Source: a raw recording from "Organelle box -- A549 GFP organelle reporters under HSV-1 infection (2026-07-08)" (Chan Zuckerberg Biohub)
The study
Live A549 human lung adenocarcinoma cells, each well carrying one GFP organelle marker, are filmed either uninfected or after addition of mCherry-tagged herpes simplex virus 1 at MOI 3. With this marker there are 14 uninfected and 21 infected fields.

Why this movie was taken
It is an uninfected control, one of many fields collected to compare organelles and cells with and without virus; it was not chosen for what it shows. Top left: GFP-tagged ATP1B3, a plasma membrane marker, as a maximum projection that may not span the whole cell depth. Top right: label-free phase, one plane. Bottom left: virus mCherry channel, one plane (it fills infected cells; no virus was added here). Bottom right: Hoechst (DNA), one plane. Spinning-disk confocal, 0.351 µm per pixel. Seven frames, 3 h apart, at 0 to 18 h after virus was added to the infected wells. Cells can move, divide or detach unseen between frames. Fluorescence is reduced in size and shown at gamma 0.7 with fixed contrast, so the brightest parts can saturate; bleaching, drift and focus are uncorrected. Fields of one well may overlap and are not independent replicates.

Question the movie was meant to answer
Without virus, how do cell shape, cell number and arrangement, the ATP1B3 signal and the nuclei behave over 18 h?

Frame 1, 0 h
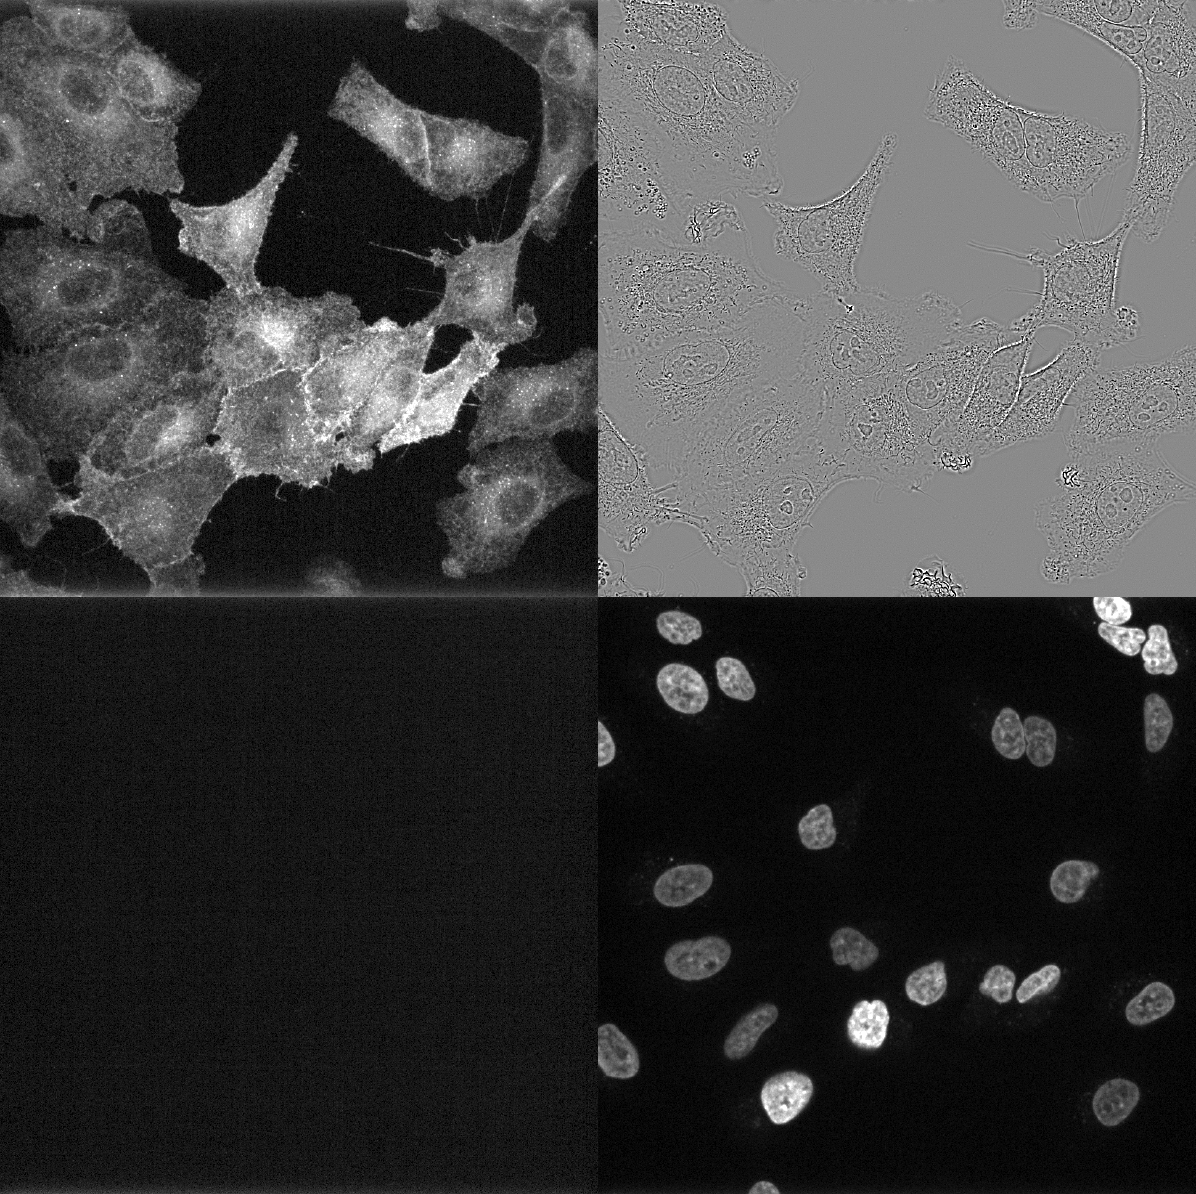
These are A549 cells, a lung adenocarcinoma line that grows as loosely cohesive epithelial islands whose edge cells crawl into open space. ATP1B3 is a β subunit of the Na⁺/K⁺-ATPase. β subunits are known to pair with the catalytic α subunit in the ER and escort it to the plasma membrane, where the pump maintains the sodium and potassium gradients. The GFP tag should therefore outline cells and also reveal pump subunits in transit. With no virus added, the movie asks how growth, migration and membrane trafficking proceed unperturbed over 18 h.

At the start the culture is subconfluent and adherent, with about 25 nuclei in patches separated by bare substrate. ATP1B3 marks cell-cell contacts and ruffled free edges, while the haze over cell bodies probably combines upper and lower membranes in the projection. Perinuclear signal and scattered puncta suggest ER/Golgi and endosomal pools. Expression differs between neighbours, strongest in the central cluster. Thin processes extend from one cell near the gap, either filopodia or retraction fibres, and tapered cells suggest motility that one frame cannot prove. Nuclei are mostly smooth ovals with textured chromatin and no clear mitotic figures; a few stain brighter, perhaps from DNA content, compaction or dye uptake. The mCherry channel is at background, as expected without virus.

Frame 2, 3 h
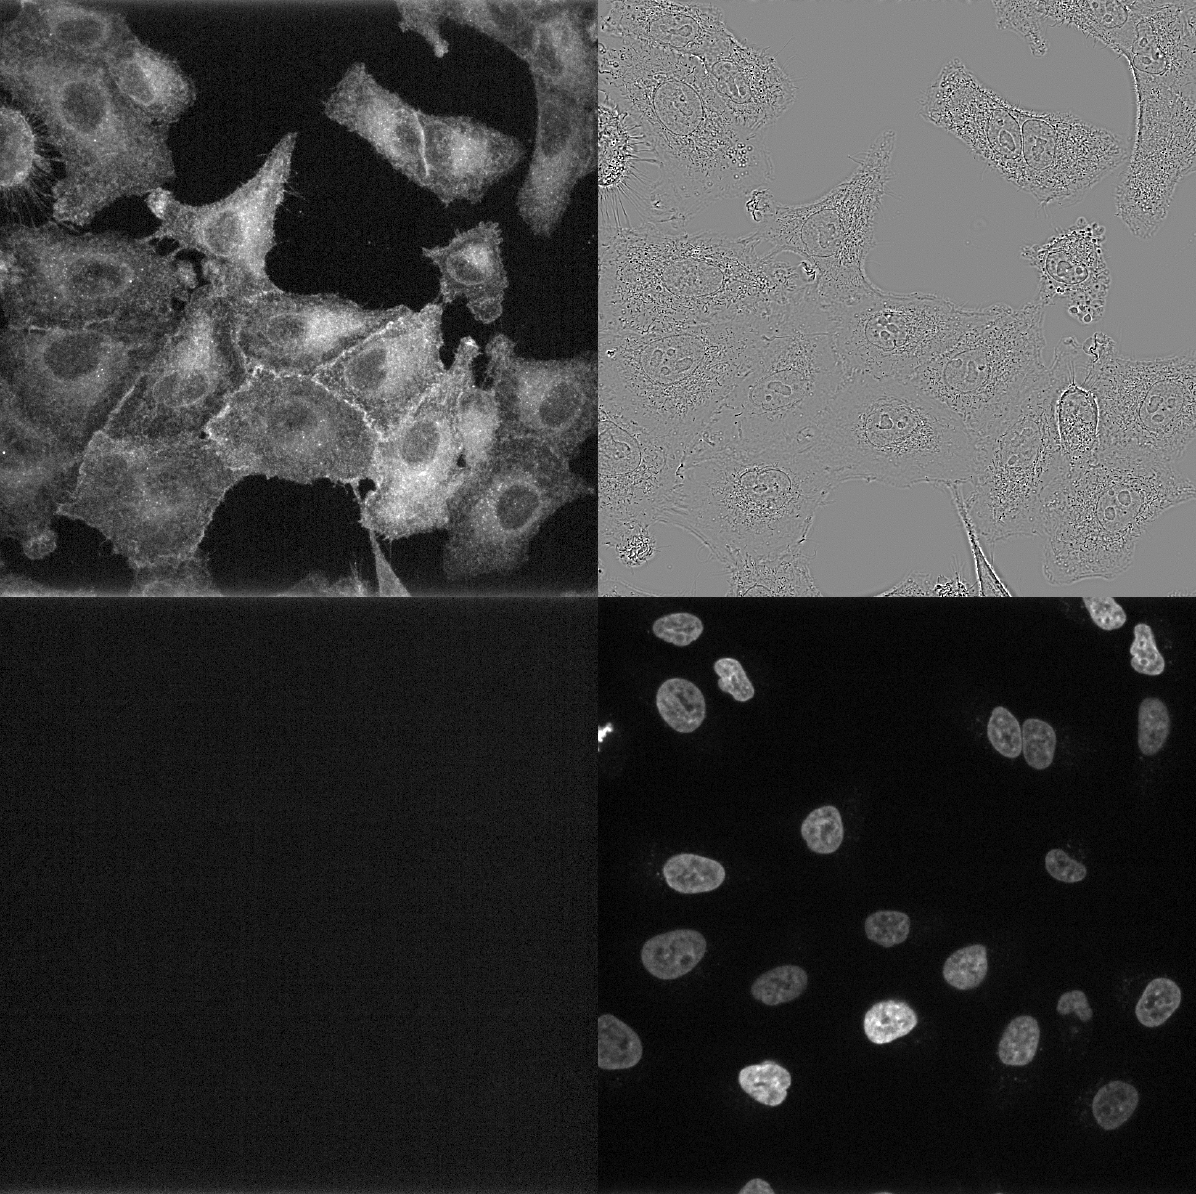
The island is reorganising through crawling and spreading, and one cell has entered mitosis. At the left edge, a cell that was flat with an interphase nucleus has rounded up. It stays tethered by radial, ATP1B3-labelled retraction fibres, and its DNA is bright and compact. Such fibres are known to anchor dividing cells and guide re-spreading (PMC7614879); the field edge hides the mitotic stage.

In the central cluster, cells have spread and shifted toward the right-hand pair, filling the slot between them and joining two islands. ATP1B3 lines their longer, straighter contacts, while the strongest cell-body signal has faded, probably as overlapping or thick membrane flattened, though bleaching or focus could contribute. The bridging cell has let go of the cell above and of most of the island below, so the small hole it helped enclose has opened into the bare gap. It has contracted into a compact, knobbly-edged cell whose nucleus covers about a third less area in this single plane: detachment during migration or early stress, not clearly death. In the newly joined lower-right group, a narrow cell has also drawn in and stands taller, with refractile sides in phase. The tapered cell keeps its tip while broadening onto the island. Nuclear number remains about 24, and mCherry stays at background.

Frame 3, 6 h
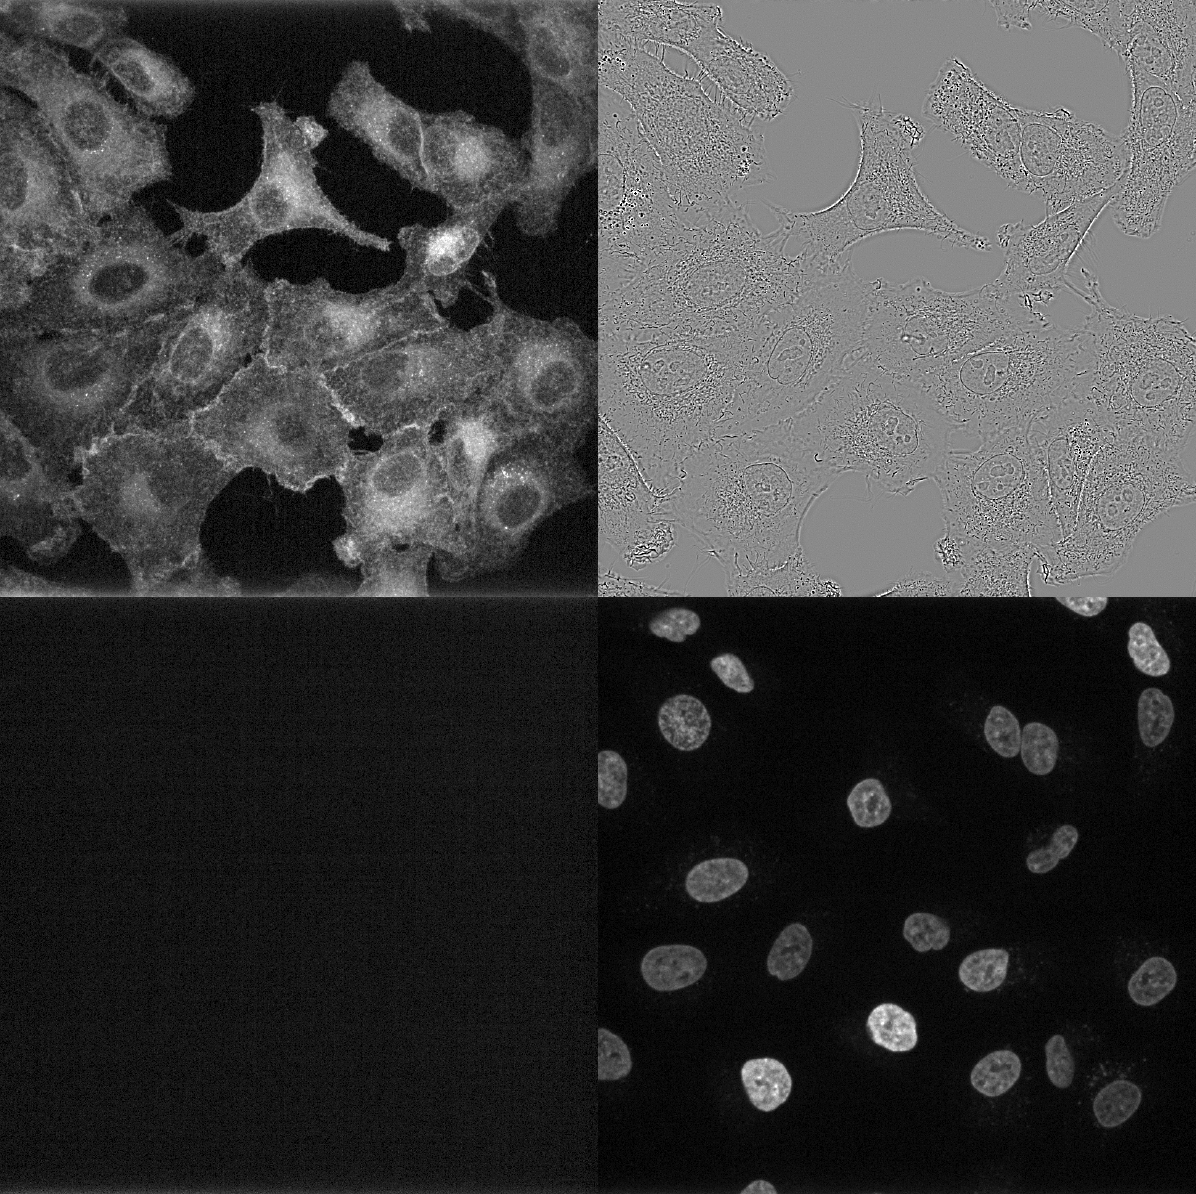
The left-edge cell has left mitosis: the rounded, fibre-tethered body is replaced by a spread cell with an interphase nucleus. Only one nucleus is visible there, so a sister may lie outside the field. Nearby, another cell is probably entering prophase: its nucleus has become rounder and coarsely granular with Hoechst, and the nucleoli and sharp nuclear outline that phase showed at 3 h can no longer be made out. A slit crossed by thin fibres has opened between it and its neighbour, perhaps early mitotic retraction.

The compact bridging cell has re-spread and again links the upper cells and the central island, so its earlier contraction was reversible, which weakens the early-stress reading. Its nucleus, which carried a small side bud at 0 h and was bean-shaped at 3 h, is now constricted into two lobes; stretching may have sharpened a lobed shape that was already there. ATP1B3 is concentrated beside it, probably in a Golgi or recycling pool. The narrow cell in the lower-right group has flattened too.

The tapered cell has advanced into the gap and extended a long process toward the bridging cell; its concave edges suggest contractile tension between adhesions. ATP1B3 still lines the contacts, though a small hole has opened at one junction, showing they remodel. Perinuclear puncta are clearer in several cells, from trafficking or focus. About 24 nuclei remain; mCherry stays at background.

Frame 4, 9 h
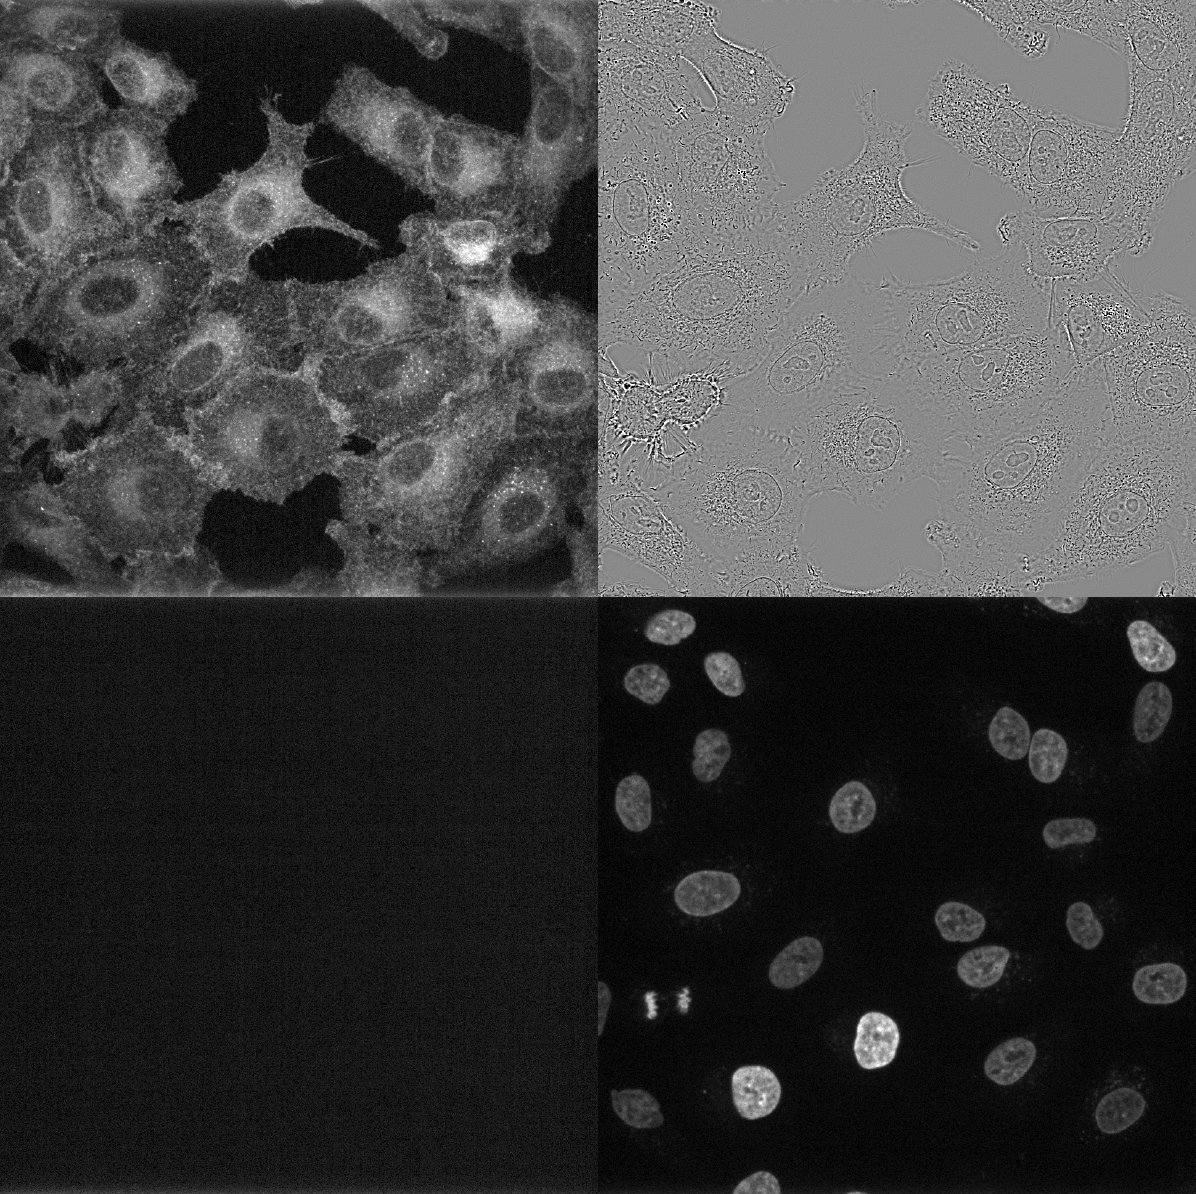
The culture is proliferating: one division has finished and another cell is in late anaphase and already cleaving. Where the round, granular nucleus sat at 6 h, two smaller interphase nuclei now occupy separate spread cells and together carry about the mother's Hoechst signal, supporting the earlier reading of prophase. At the left edge, a cell with a smooth oval nucleus at 6 h now has two parallel, compact chromosome plates about 11 µm apart. Its body has drawn in to two rounded lobes joined by a waist midway between the plates, so the cleavage furrow is well advanced and cytokinesis is under way. ATP1B3-labelled retraction fibres span the bare crescents it has left on either side.

The narrow cell in the lower-right group has apparently migrated more than two nuclear lengths to lie beside the bridging cell; its slim nucleus and strong juxtanuclear ATP1B3 pool suggest its identity across the 3 h gap. It fills the hole there, while its former neighbours spread into the vacated space. The bridging cell has broadened and its nucleus is less constricted though still slightly waisted. The tapered cell keeps its process but has lost a side lobe, leaving thin fibres. mCherry stays at background.

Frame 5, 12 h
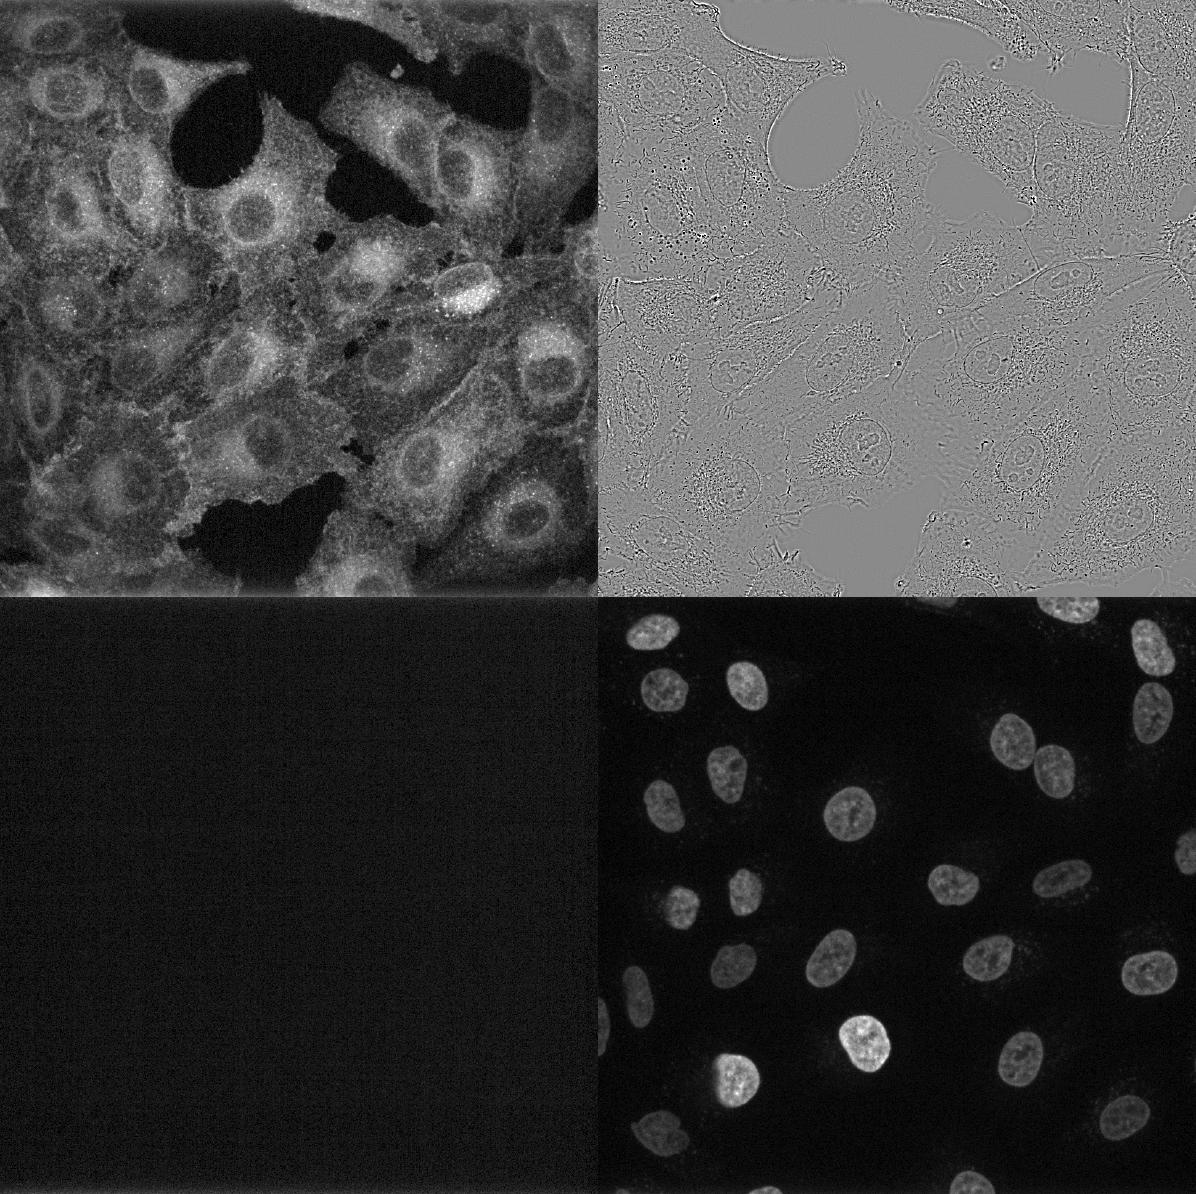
The culture is still dividing and closing its gaps. The 9 h anaphase has resolved into two flat cells with smooth interphase nuclei, now well apart, so abscission and re-spreading were probably largely complete within 3 h. The cell above, which had a large oval nucleus at 9 h, has been replaced by two cells with small, textured nuclei. It very likely divided unseen between frames; the pair together carry about the mother's Hoechst signal, and its large nucleus fits replicated DNA.

Two neighbours have closed most of the hole beneath the tapered cell, leaving a pinhole. The tapered cell has spread its lamella downward, absorbing its thin side process, while the central-island cell below has crawled up into the space, carrying its nucleus about 13 µm and its juxtanuclear ATP1B3 pool with it. Small pinholes have opened along that cell's trailing side. The tapered cell's upper-left neighbour has extended a long arm, leaving a smooth, concave-edged space between them, which suggests tension along contractile actin.

Only one cell with a very strong juxtanuclear ATP1B3 pool remains near the bridge, probably the bridging cell moved downward and stretched. The narrow cell may have reached the right edge, where a new nucleus appears, but its identity is uncertain. mCherry stays at background.

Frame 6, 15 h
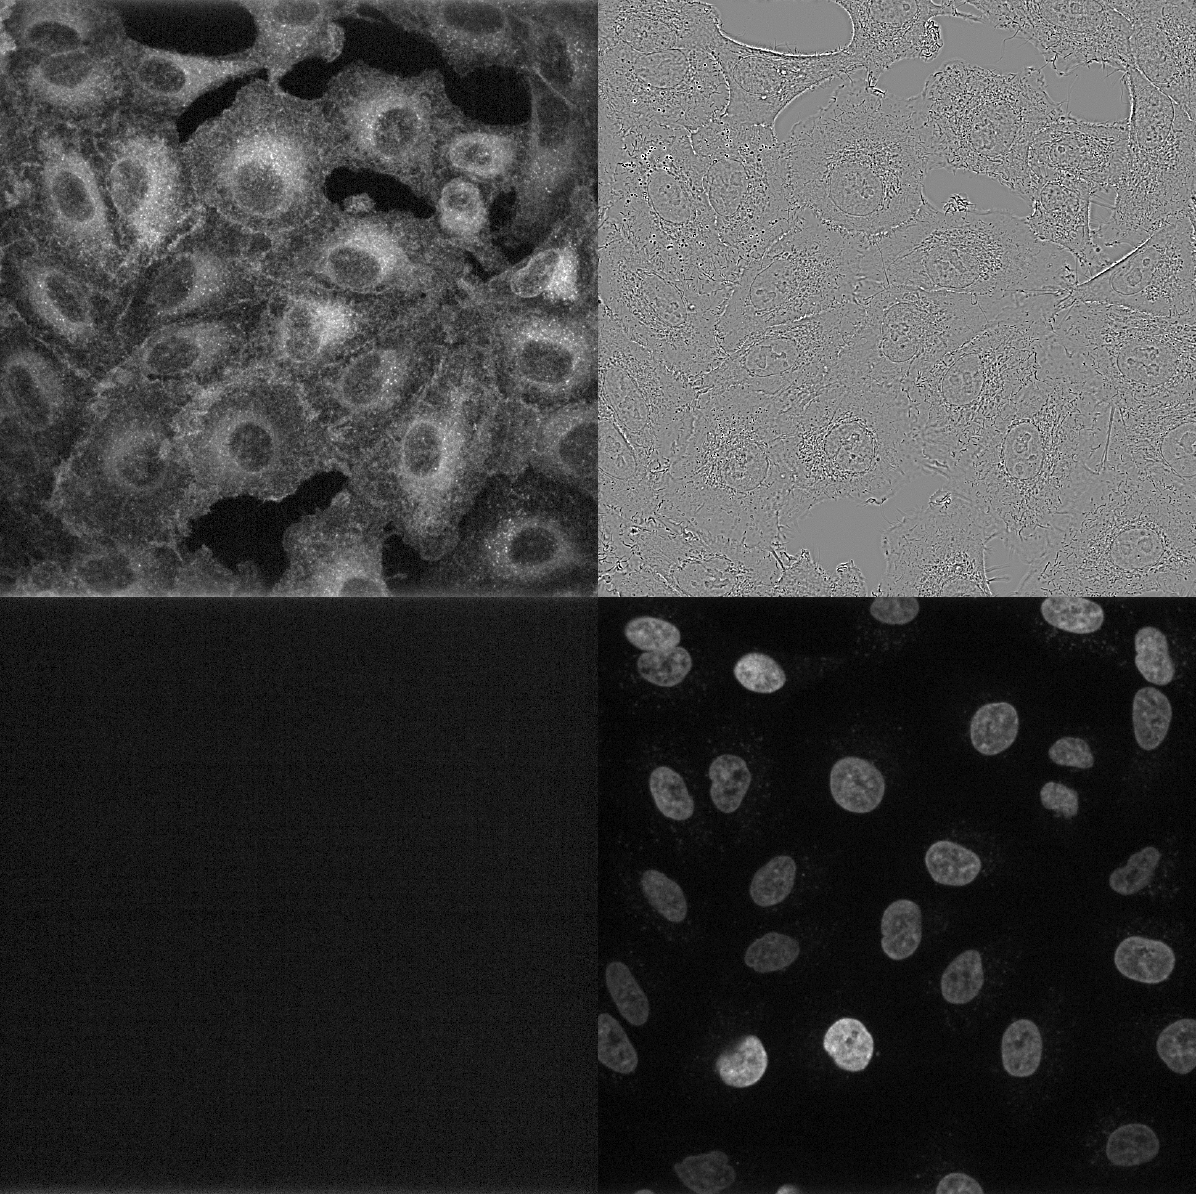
The culture is still dividing, migrating and filling its gaps. The right-hand cell of the upper pair has been replaced by two compact cells with small, irregular nuclei, very likely sisters from a division missed between frames. ATP1B3 looks strong over them, probably because their membrane is still folded or stacked before re-spreading; new small gaps beside them fit mitotic retraction. By contrast, the small-nucleus pair attributed to division at 12 h now has larger, smoother oval nuclei farther apart, consistent with G1 growth and supporting that reading.

The tapered cell has rounded into a broad sheet, reducing the concave-edged gap below its neighbour's arm to a sliver, while another cell has crawled in from above and met that arm. The central pinholes have sealed and the lower gap has shrunk, although a narrow gap opened beside it.

The strong-pool cell has probably migrated to the right edge, but a cell already there could be mistaken for it. About 30 nuclei are now visible, partly through immigration. mCherry stays at background.

